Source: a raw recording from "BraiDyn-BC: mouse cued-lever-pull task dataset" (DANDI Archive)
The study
25 mice were imaged across the dorsal cortex over 15 sessions while learning to pull a lever with the right forelimb within 1 s of a tone and hold it for water. Rest and sensory-stimulation recordings were also collected.

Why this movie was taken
It is one recording of many, not chosen for what it shows, and may be uneventful. Awake, head-fixed female VGluT1-Cre::Ai162 mouse VG1-GC#73, 130 days old, training day 12. GCaMP6s in excitatory neurons, seen through intact skull, reports population calcium activity, not single cells. Olfactory bulbs top, visual cortex bottom, left hemisphere left. Left panel: blue-excited fluorescence, fixed contrast. Right panel: blue minus violet dF/F against each pixel's 25th percentile in the clip, -5.3% (black) to +31.2% (white); some vessel signal may remain. Clip 0-59.4 s, 199 frames, each averaging 9 raw frames (about 0.3 s), so faster changes are blurred. Spatial scale not recorded. Tones (0.2 s): missed at 3.9, 8.1, 12.8, 17.6, 45.1 s; followed by a successful pull at 50.1 s; water 50.3 s. Other lever pulls occur between 21.8 and 46.5 s; later pulls 50.2-56.9 and 58.1-59.4 s. Licks are scattered from 4.1 s, longest 50.5-53.4 and 54.1-56.1 s.

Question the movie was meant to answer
Does cortical activity change around tones, lever pulls, licking, water and body movement, and if so where and when?

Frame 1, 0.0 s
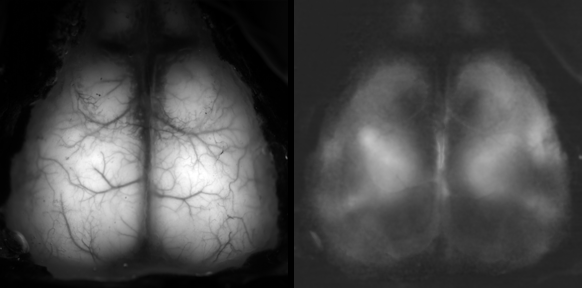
The excitatory neurons of this mouse's dorsal cortex carry GCaMP6s, which brightens when spikes and synaptic input raise calcium. Through intact skull, each point pools many cells and their neurites, and the sensor's slow decay lets activity linger for a second or so. Behind the olfactory bulbs lie frontal motor areas, then limb, trunk, face and whisker somatosensory cortex, with retrosplenial cortex along the midline and visual cortex at the back. These areas are linked through thalamus, callosum and corticocortical axons, so movement typically recruits many of them together; in another task, widespread bilateral activity appeared on trials with movement and was absent without it (PMC8324299). The experiment asks how a tone, a right-forelimb pull (mainly controlled by left motor cortex), licking and water engage this network.

The cortex is already active, before any tone, pull or lick listed for this clip. Somatosensory cortex on both sides, probably its limb and trunk territory, stands 15-20% above its own low level. Anterolateral frontal cortex and a right lateral, probably face-related, patch are raised to about 10-14%, while medial frontal and visual cortex are quieter. The load sensor averages 0.8 of its session mean over the opening 2 s, so this near-symmetric pattern fits limb or postural movement better than a purely internal fluctuation. The sharp midline streaks follow the sagittal sinus and come from the vessel rather than neurons.

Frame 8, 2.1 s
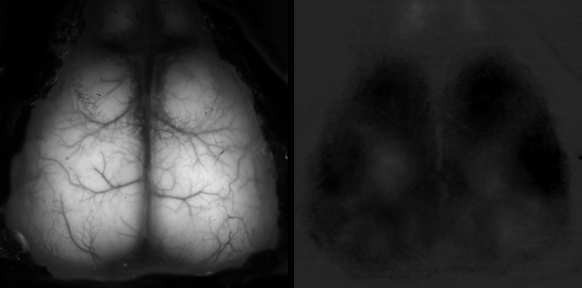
The excitatory network is winding down from its opening burst, still before the first tone, pull or lick listed here; a tone just before the clip cannot be excluded. Activity peaks at about 0.3 s, strongest in the limb and trunk somatosensory areas of both hemispheres, with arms reaching toward lateral and posterior parietal cortex. Frontal and visual cortex fall back first and are near or below their low reference by 1.2 s, while the somatosensory cores fade more slowly, leaving only a faint trace, clearer on the left, at 2.1 s. Firing has probably dropped sharply, with calcium clearance and the sensor's decay setting the tail; the longer somatosensory tail could mean a higher peak or continued input from the body.

Frontal and lateral, probably whisker and face, cortex now sit below reference, suggesting a quiet state after the burst, though delayed blood inflow left by imperfect correction could deepen the dip. The midline streak vanished by 0.3 s while the left limb core still brightened, so it is not neuronal, and it left too quickly for slow blood inflow; a brief movement-linked effect at the vessel is more likely.

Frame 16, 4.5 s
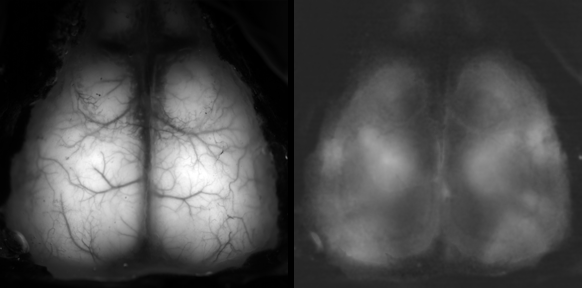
The cortex leaves its quiet state before the tone, so this burst does not begin as a response to sound. Right whisker and medial frontal cortex stir at 2.7 s, and by 3.0 s anterolateral frontal motor cortex is active on both sides, with a weaker medial band reaching retrosplenial cortex, while limb and trunk somatosensory cortex stays low. By 3.6 s activity has shifted to medial frontal, retrosplenial and visual cortex, strongest in a left posterior focus near 25%. The load sensor is low over 2-4 s (0.3 of its session mean), so this early phase is not accompanied by much gross body movement; the visual focus could be visual input or a spontaneous visual event.

The visual focus is already weakening at 3.9 s. Limb and trunk somatosensory cortex then jumps by about 8% in one step at 4.2 s, just after the 3.9 s tone and with the first lick at 4.1 s, and by 4.5 s it stands out on both sides with lateral, probably face, cortex. This fits sensory feedback from licking and body movement. The tone may have triggered that movement, but 0.2 s separates them, and no pull follows.

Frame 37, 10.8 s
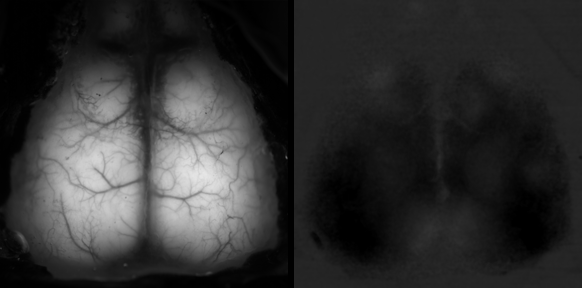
The cortex runs through nearly the same sequence again, now around the 8.1 s tone. The earlier burst drains by 5.4 s, leaving limb and trunk somatosensory cortex last. By 6.6 s medial frontal motor cortex and lateral, probably whisker, cortex are active on both sides while the limb areas are low. By 7.8 s, still before the tone, activity extends through retrosplenial cortex to a left visual patch, as it did before the first tone.

At 8.4 s both limb and trunk areas jump by about 7%, as the mouse licks (8.2-8.7 s); they peak near 9.0 s with lateral cortex and fade by 9.6 s. The load sensor averages 0.9 over 8-10 s against 0.2 over 6-8 s, so body and mouth feedback is the best reading of this phase. Because the licks follow the tone by 0.1-0.2 s for the second time, tone-triggered licking is possible, while the pre-tone phase may be anticipation or a slow internal rhythm. No pull follows.

The olfactory bulbs brighten faintly at 5.4 and 9.6 s, trailing each limb peak, perhaps with sniffing. By 10.8 s posterolateral cortex falls below reference, from reduced firing or residual blood signal.

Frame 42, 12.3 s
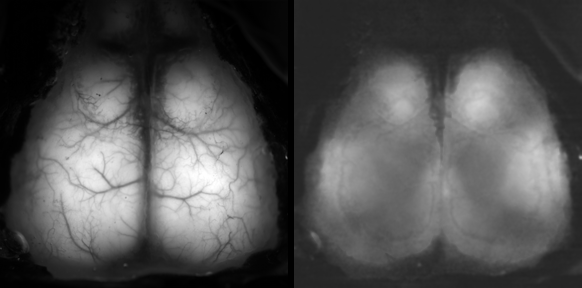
The cortex leaves its low state and builds toward a third broad burst before the 12.8 s tone, so that tone cannot have caused it. Retrosplenial and medial visual cortex lead at 11.1 s, with a weaker band reaching medial frontal cortex. By 11.4 s medial frontal motor cortex, lateral, probably whisker, cortex and posterolateral visual patches are active on both sides. This pattern grows slowly until 12.0 s, then nearly the whole dorsal cortex jumps at 12.3 s, strongest in frontal motor and lateral cortex (about 16-21%), while the limb and trunk cores lag at 11%.

The jump coincides with a lick at 12.3-12.4 s, half a second ahead of the tone. Licking early in the interval's last second, with whisking or facial movement and rising arousal, would engage frontal and lateral cortex together, and it makes anticipation of the tone plausible. The cortex shows no appreciable displacement and its raw fluorescence rises as much, so the jump is not a motion effect. The order of the build-up varies: posterior cortex now leads, and bilateral visual activity argues against the left-sided focus being a fixed step.

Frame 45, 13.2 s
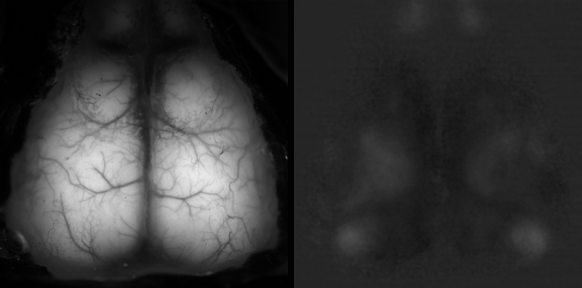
The third burst is ending, and the fall begins too early for the tone to be its likely cause. Frontal motor cortex has already dropped sharply by 12.6 s, from about 18% to 11%, while limb and trunk somatosensory cortex holds its level on both sides. The burst peaked with the 12.3-12.4 s lick, before the 12.8 s tone, so here the tone cannot have startled the mouse into moving. A frontal-to-limb sequence around a self-initiated lick fits better, with body feedback outlasting the motor phase.

By 12.9 s most cortex is dim, with the limb and trunk areas lingering, and by 13.2 s medial frontal cortex is below reference. A drop this quick for GCaMP6s suggests that residual blood signal deepens it.

Against this decline, a compact posterolateral visual focus appears in each hemisphere by 13.2 s. This suggests a local burst synchronised across the midline, either spontaneous, visually driven or linked to the tone. The olfactory bulbs brighten faintly again as the burst fades, possibly with sniffing.

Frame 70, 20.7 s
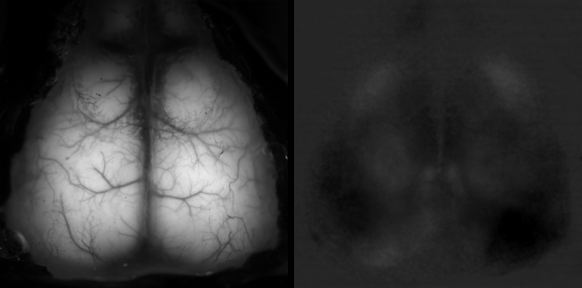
The cortex runs a fourth cycle, and its broad phase again comes with licking and ahead of the tone. Medial frontal, retrosplenial and lateral, probably whisker, cortex lead at 14.4 s. By 15.6 s activity fills frontal motor and medial visual cortex, while the limb and trunk areas stay low. The mouse licks at 16.6-16.8 s, and by 16.8 s nearly all dorsal cortex is active. The limb and trunk areas climb on to about 17-20% at 17.4 s, before the 17.6 s tone could act, and by 18.3 s they and lateral somatosensory patches remain after frontal cortex has fallen, with the olfactory bulbs brightening again.

Licks now fall at 4.1, 8.2, 12.3 and 16.6 s, about 4.2 s apart, while the tones come at slightly longer spacing. The mouse's own licking rhythm therefore drifts ahead of the tones, and the broad bursts go with the licks. That supports anticipation or an internal rhythm over simple tone-triggering.

Cortex is quiet by 19.2 s. A weak limb rise, stronger on the left, passes at 19.8-20.1 s with no lick or pull listed, then anterolateral frontal and retrosplenial cortex stir at 20.7 s. The dark right posterolateral patch could be reduced firing or residual blood signal.

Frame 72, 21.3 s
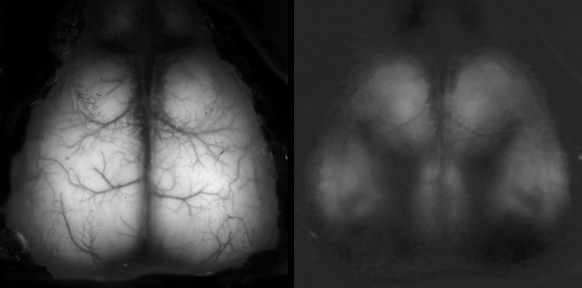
The cortex launches a fifth burst with no listed tone since 17.6 s, further evidence that these bursts don't need sound. The early phase is brief and shifting: by 21.0 s anterolateral frontal activity has dropped below reference, while retrosplenial cortex strengthens, medial frontal cortex begins to rise and posterolateral visual patches appear on both sides, stronger on the left. By 21.3 s the visual patches are gone, and frontal motor, lateral (probably whisker) and retrosplenial cortex are active together in both hemispheres, while the limb and trunk areas between them stay low.

This burst comes about half a second before the first listed lever pull, so it could include movement preparation. However, its symmetry does not single out right-forelimb control, and the same pattern preceded bursts without pulls, so arousal with whisking or facial movement fits equally well.

The right posterolateral patch that was dark at 20.7 s recovers within 0.3 s, faster than blood flow usually changes, which favours reduced firing there over residual blood signal.

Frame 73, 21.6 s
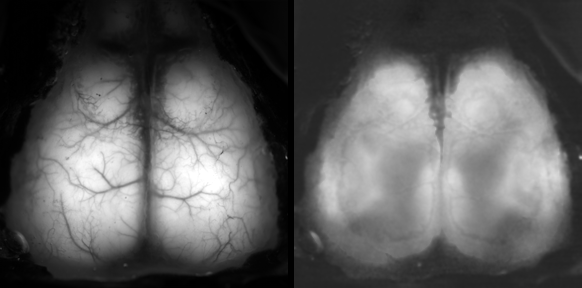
The fifth burst spreads across nearly the whole dorsal cortex within one 0.3 s step, just before or around the first listed pull at 21.8 s. Excitatory neurons in frontal motor, lateral (probably whisker and face) and medial retrosplenial cortex, already active at 21.3 s, brighten most. Visual cortex now joins, while the limb and trunk areas rise from their low level but still lag. Raw fluorescence rises too, so correction alone does not create the burst.

Such rapid, symmetric recruitment fits a shared arousal or movement-related drive through thalamus, callosum and corticocortical links. Movement preparation may contribute, and averaging could include the pull's onset, but left motor cortex shows no clear excess to mark right-forelimb control. The lagging limb areas suggest that body feedback has not yet peaked.

The right posterolateral patch's earlier recovery was only brief: it was low again at 21.3 s, and it now rises but stays weaker than surrounding cortex.

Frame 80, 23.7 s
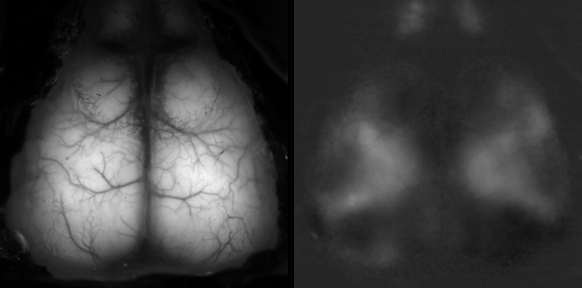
The left limb cortex now gives a strongly side-specific signal, matching a right-forelimb pull. At 21.9 s, as the pull and licking start at 21.8 s, neurons in the left, probably forelimb, sensorimotor cortex jump from 18% to 29% while the matching right area stays near 20%. This asymmetry was absent at 21.6 s, so it fits motor output and touch or joint feedback during the pull better than long preparation; passive movement of the forelimb alone activates the contralateral forelimb somatosensory area and adjoining motor cortex (PMC10097678).

The left forelimb area holds about 30% through 23.1 s, spanning the whole pull (21.8-22.9 s), with the right 9-12% lower. Frontal and retrosplenial cortex fade from 21.9 s as activity spreads backward, probably into hindlimb and trunk territory. By 22.8 s the two hindlimb-trunk cores are about equally strong, both at the display ceiling, suggesting bracing by other limbs or whole-body movement; the load sensor averages 1.8 over 22-24 s. By 23.7 s modest, nearly symmetric limb activity remains, with arms toward posterolateral cortex, while medial frontal cortex is low.

The frontal-to-limb sequence thus recurs with a lateralised pull component added. The olfactory bulbs brighten from 22.2 s, behind the limb rise, possibly with sniffing.

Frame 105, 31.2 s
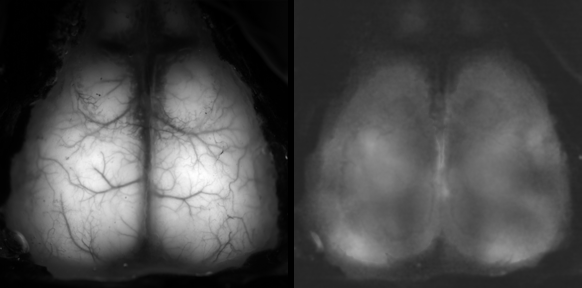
The cortex keeps cycling without any tone, and its limb bursts now follow the mouse's own pulls and licks. After a brief pull at 24.0 s, nearly all dorsal cortex sinks below reference by 24.9 s, deepest in right posterolateral visual cortex; the olfactory bulbs do not dip, arguing against a global light change. A modest burst at 26.1-26.4 s, in medial frontal, right whisker and left visual cortex, has no listed lick or pull, and limb cortex reaches only about 8%.

With the pull at 27.6-28.1 s and licks at 27.7-28.2 s, both limb areas jump at 27.9 s to about 17%, with anterolateral, probably mouth and face, cortex. The two forelimb areas rise equally, so this pull leaves no contralateral forelimb excess.

Right visual cortex then fires the strongest local event so far: it starts at 30.0 s, exceeds the 31% display ceiling at 30.3 s with about half as much in left visual cortex, and halves by 30.9 s. Raw fluorescence rises as much, so the slight brain shift at 30.3 s is not its source; visual input or spontaneous excitation could be, and ongoing activity is known to be less bilateral in monocular visual cortex (PMC6510533). The next pull, at 30.8-31.1 s, brings broad activity with a limb jump by 31.2 s, left forelimb slightly ahead.

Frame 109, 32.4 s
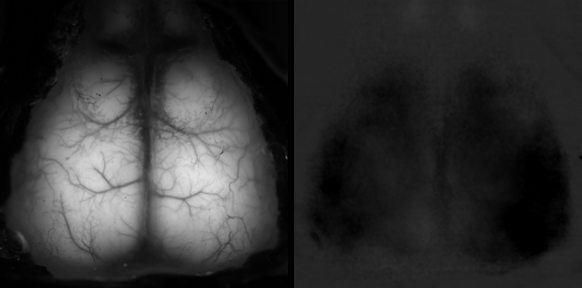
The cortex shuts down its broad burst in about a second, just after a right-forelimb pull at 30.8-31.1 s with a lick at 30.9 s, and limb and trunk somatosensory areas are again the last to fade. By 31.5 s medial frontal and retrosplenial cortex have dropped sharply, while the left limb area nearly holds its level and the visual patches weaken. The left forelimb area stands at 12% against 7% on the right, and still leads at 31.8 s, as feedback from the right forelimb would produce. A right anterolateral, probably face-related, patch remains too.

By 32.4 s lateral and frontal cortex is below reference on both sides, deepest across right posterolateral cortex, whereas medial posterior cortex stays nearer baseline. Raw fluorescence dims too, so firing has probably fallen widely, with delayed blood inflow perhaps deepening the trough. This resembles the low state at 24.9 s. The olfactory bulbs again brighten as cortex fades, then weaken.

The midline streak vanished within 0.3 s, too fast for slow blood inflow and so more likely a brief vessel effect tied to the movement.

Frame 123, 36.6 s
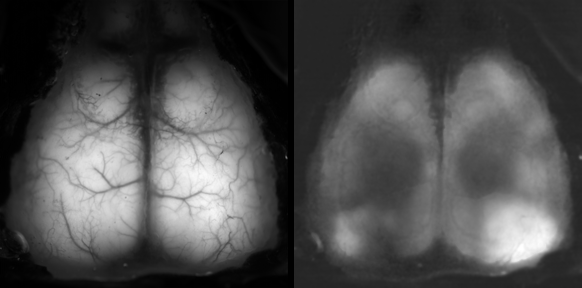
The cortex completes one tone-free cycle around another pull and enters the next, which concentrates in right visual cortex. By 33.0 s medial frontal motor, lateral (probably whisker) and visual cortex are active on both sides, strongest in the left visual patch. The mouse pulls at 33.5-33.8 s and licks at 33.7 s, and by 33.9 s the limb and trunk areas take over at about 9-13%, only slightly brighter on the left. Body feedback after frontal and whisker activity fits, with little sign of a lateralised forelimb signal.

Most activity drains by 34.5 s, leaving a left visual focus and faint limb activity; by 35.1 s the limb and lateral frontal areas are below reference. Visual cortex on both sides leads the recovery at 35.4 s, joined by frontal and retrosplenial cortex by 36.0 s. At 36.6 s right visual cortex surges to about 30%, in raw fluorescence too, while limb areas lag. No lick or pull is listed at that moment, so local visual input or spontaneous excitation, added to shared arousal, could explain this lopsided surge.

The midline streak loses two-thirds of its contrast within 0.3 s of its 33.9 s peak, leaving a faint trace for about a second, so a quick movement-linked effect dominates with a little blood signal behind it.

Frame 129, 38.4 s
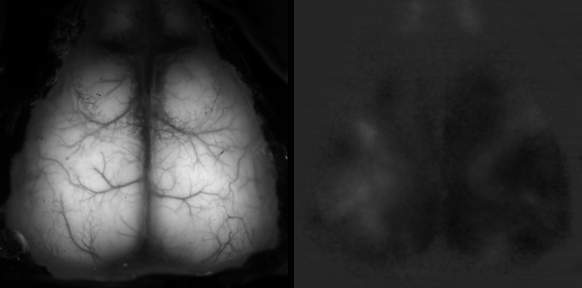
The right visual surge collapses while the limb and trunk somatosensory areas take over, so the cortex completes another tone-free cycle in its usual order. Frontal and retrosplenial neurons are already fading by 36.9 s as right visual cortex holds, then visual activity falls steeply by 37.2 s, just as the limb cores begin to rise. Its outlasting the frontal phase suggests partly separate local or visual drive.

The mouse pulls at 37.3-37.6 s and licks at 37.4-37.6 s, and both limb areas jump at 37.5 s. The left forelimb area reaches 13% against 8% on the right at 37.8 s, and this lead persists to 38.1 s, a modest contralateral signal for the right-forelimb pull on top of bilateral body feedback; the right limb activity arches toward anterolateral, probably face, cortex. The midline streak and vessel outlines last only the 37.5 s frame, matching the movement, but the cortex stays in register and the limb signal outlives them.

By 38.4 s most cortex is below reference, deepest in right lateral, probably whisker, cortex, while a weak left limb trace lingers. The olfactory bulbs, dark during the visual surge, brighten as cortex fades; sniffing is possible, but such opposition could also include a blood-related component.

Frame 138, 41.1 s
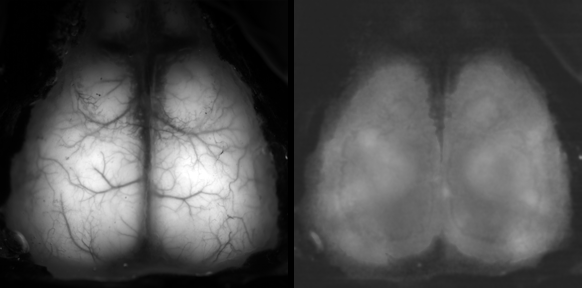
The cortex falls into one of its deepest low states, then builds another tone-free burst in the familiar frontal-to-limb order, ending in a pull. At 39.0 s nearly all of it is below reference, lowest in posterolateral visual cortex, especially on the right, and the olfactory bulbs have lost their late brightening. Excitatory neurons restart in medial frontal motor cortex by 39.3 s, joined by lateral, probably whisker, cortex and visual patches on both sides by 39.6 s.

The limb and trunk cores stay dark through 40.2 s while retrosplenial and visual cortex strengthen, so they are held out of this phase, perhaps by local inhibition or little body input. Activity is broad by 40.8 s, strongest in right whisker and visual cortex. The mouse pulls at 40.8-41.1 s and licks at 40.9 s, and by 41.1 s the limb areas jump to about 15% on both sides as medial visual cortex weakens. The frontal build-up therefore precedes this self-initiated pull by more than a second, as preparation or arousal would, whereas the limb areas move with it.

The anterior midline stays dark and the vessels stay in register, so neither sinus signal nor brain displacement is needed to produce these bursts.

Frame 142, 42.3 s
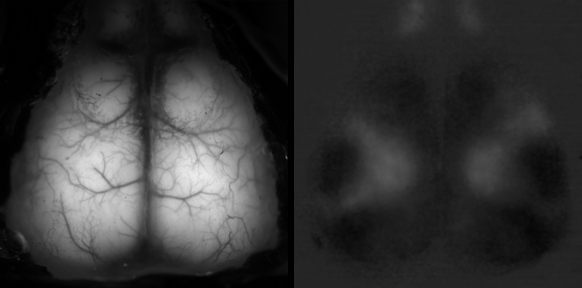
The limb and trunk somatosensory areas take over the tone-free burst as the rest of the cortex shuts down after the 40.8-41.1 s pull. Both cores brighten sharply by 41.4 s to about 18-20%, while frontal activity falls and the vessel outlines fade. This opposite change makes brain movement an unlikely source of the limb signal. The hindlimb-trunk cores are nearly symmetric, which fits whole-body movement feedback, but farther forward the left, probably forelimb, area reaches 18% against 12% on the right. That excess fits the right-forelimb pull, trailing it by a few tenths of a second.

By 41.7 s, each active core sends one arm toward anterolateral, probably mouth and face, cortex and another toward posterior parietal cortex. The whisker cortex between them dims and is below reference by 42.0 s on the right and 42.3 s on the left. Ending whisking or local inhibition could separate these neighbouring body maps, with residual blood signal perhaps deepening the dip. The visual patches fade by 42.0 s.

By 42.3 s the limb cores and a right face-area patch are weak, while frontal, whisker and posterolateral visual cortex sit low. The olfactory bulbs brighten from 41.4 s, repeating their late rise; sniffing remains unproven.

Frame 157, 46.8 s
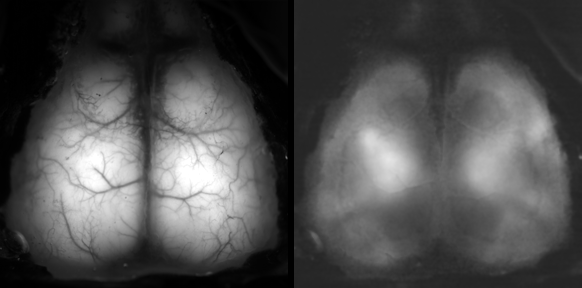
The cortex separates frontal and whisker activity from limb activity, then strongly recruits limb cortex when the mouse pulls. After weak midline and anterolateral frontal activity, excitatory neurons in medial frontal motor and lateral, probably whisker, cortex are strongly active on both sides by 44.4 s, while limb cortex stays at or below about 4%. No lick or pull accompanies this event and the load sensor is low (0.2 of its session mean over 44-46 s), so frontal-whisker activation alone, as in whisking or arousal, does not bring the limb phase.

That activity is collapsing when the 45.1 s tone arrives, and neither frontal nor limb cortex rises in the next half second; the mouse neither licks nor pulls, and cortical sensitivity may be low so soon after a burst. Visual cortex is active instead, mainly on the right, but it was already rising at 44.7 s, so the tone did not start it.

The mouse pulls at 46.2-46.5 s, too late for reward, and licks from 46.3 s. A small left, probably forelimb, focus leads at 46.2 s (9% against 4%), and by 46.8 s both limb areas surge, the left forelimb to 23% against 17%, as contralateral control with bracing on the other side would give. Raw fluorescence brightens equally, so motion does not explain it.

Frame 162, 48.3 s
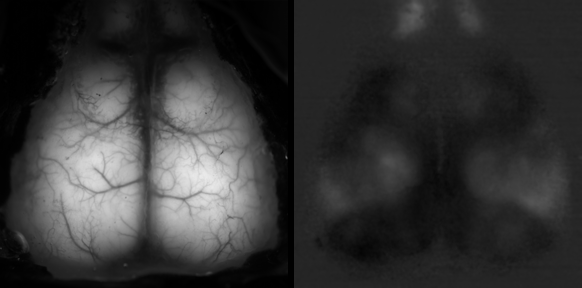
The limb and trunk somatosensory areas are releasing the network after the 46.2-46.5 s pull, and the usual frontal-first shutdown follows. Frontal motor activity is nearly gone by 47.4 s, except anterolaterally on the right, while both limb cores fade more gradually. The left keeps a small bright centre to 48.3 s, well past the last pull listed before the next tone. Sensor decay from its higher peak could explain this, with continued limb feedback possibly adding to it.

The posterolateral arms, probably parietal association cortex between whisker and visual areas, do not simply follow the cores: they hold or strengthen to 47.7 s, especially on the right, suggesting their own input. Lateral, probably whisker, cortex beside them is already low, repeating the earlier separation.

By 48.3 s lateral frontal, retrosplenial and visual cortex sit below reference, from reduced firing perhaps deepened by blood signal. The olfactory bulbs brighten from 47.1 s and stay bright at 48.3 s, so this is no global dimming; sniffing remains only a possibility.

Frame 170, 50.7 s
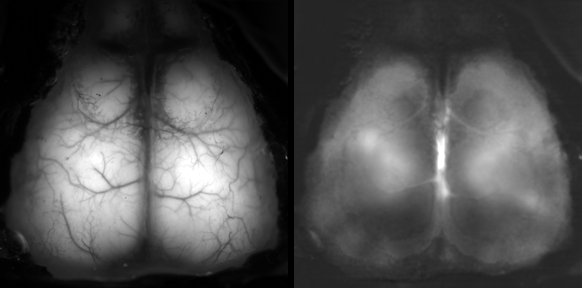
The cortex enters the rewarded trial already in its frontal-first build-up. After the limb areas drain, weak medial frontal activity and posterolateral visual foci on both sides are present by 49.5 s. By 49.8 s medial frontal motor cortex and the right visual focus have strengthened while the left focus has not, still before the 50.1 s tone; limb cortex falls well below reference and only partly recovers. The listed pull follows the tone by only about 0.1 s, very fast for a sound-triggered reaction, so the tone may have caught a movement already under way.

By 50.4 s nearly all dorsal cortex is active, with a compact left, probably forelimb, focus that has no equal on the right, matching right-forelimb movement. By 50.7 s both limb areas surge, probably adding postural feedback, while medial frontal and medial visual cortex dim. Lateral frontal and face territory stays high as licking starts, but tone, pull, water and licking overlap too closely to separate. The midline streak flashes as licking starts, probably a vessel effect of the movement; the cortex itself stays in register and its raw fluorescence brightens, so the general rise is mostly real.

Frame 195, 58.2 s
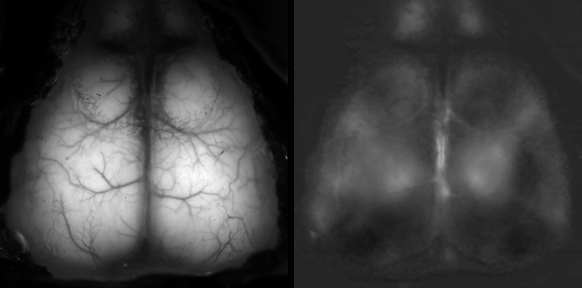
Reward consumption holds the limb and trunk somatosensory areas active on both sides without a break from 50.7 to 57.0 s: the cores never fall below about 16%, unlike the one-second bursts before. They swell three times, near 51.5, 54.0 (28%) and 57.0 s. The lever is held pulled from 50.2 to 56.9 s and the load sensor reads 1.5-2.4 times its session mean, highest over 52-56 s, so sustained body movement and posture probably keep feeding them. The cores then halve by 57.6 s as the pull ends.

Anterolateral frontal cortex and lateral, probably mouth and face, patches stay raised through the lick bouts (50.5-53.4 and 54.1-56.1 s), while whisker cortex beside them is dimmer. They do not dip in the gap between bouts, but fall within about a second and a half of the last lick, a fit to mouth movement beyond the sensed licks.

The left forelimb area leads by about 6% at 53.1-54.0 s, yet the right hindlimb-trunk core leads by 5% at 56.4-57.0 s, so bracing or hindlimb movement also contributes. Visual cortex is suppressed while limb cortex is high, the left reaching reference or below at 52.5-55.5 s. The olfactory bulbs climb steadily to about 57 s, so their brightening is not tied only to cortical fading; sniffing during reward could contribute. At 58.2 s both cores are weak, with no compact left focus despite a new pull and lick at 58.1 s.

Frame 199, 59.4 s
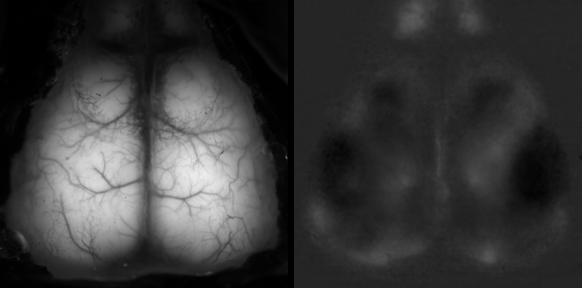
The limb network makes one small burst with the licks at 58.1-58.3 s and the start of the last pull, then shuts down while the lever is still listed as pulled, to 59.4 s. By 58.5 s limb, trunk and anterolateral, probably face, areas strengthen to about 6-15% on both sides, joined by the frontal rim, fitting body and mouth movement. Medial frontal cortex fades first by 58.8 s, leaving limb-to-face bands that are nearly gone by 59.4 s. The load sensor averages only 0.4 over these last 2 s, so a held lever without body movement does not keep limb cortex active.

The right core is slightly the stronger, with no left forelimb excess, so a listed pull does not reliably give the contralateral signal seen at 21.9 s.

Whisker cortex falls below reference by 59.1 s, deepest on the right at 59.4 s, probably from reduced firing with residual blood signal. Posterior visual cortex weakly brightens at its rim, and the bulbs stay bright, so this isn't global dimming. Across the clip, limb activity surged at all 13 onsets of licking or pulling and followed the load sensor closely (r = 0.94 over 2 s averages), whereas it had no fixed relation to the missed tones.

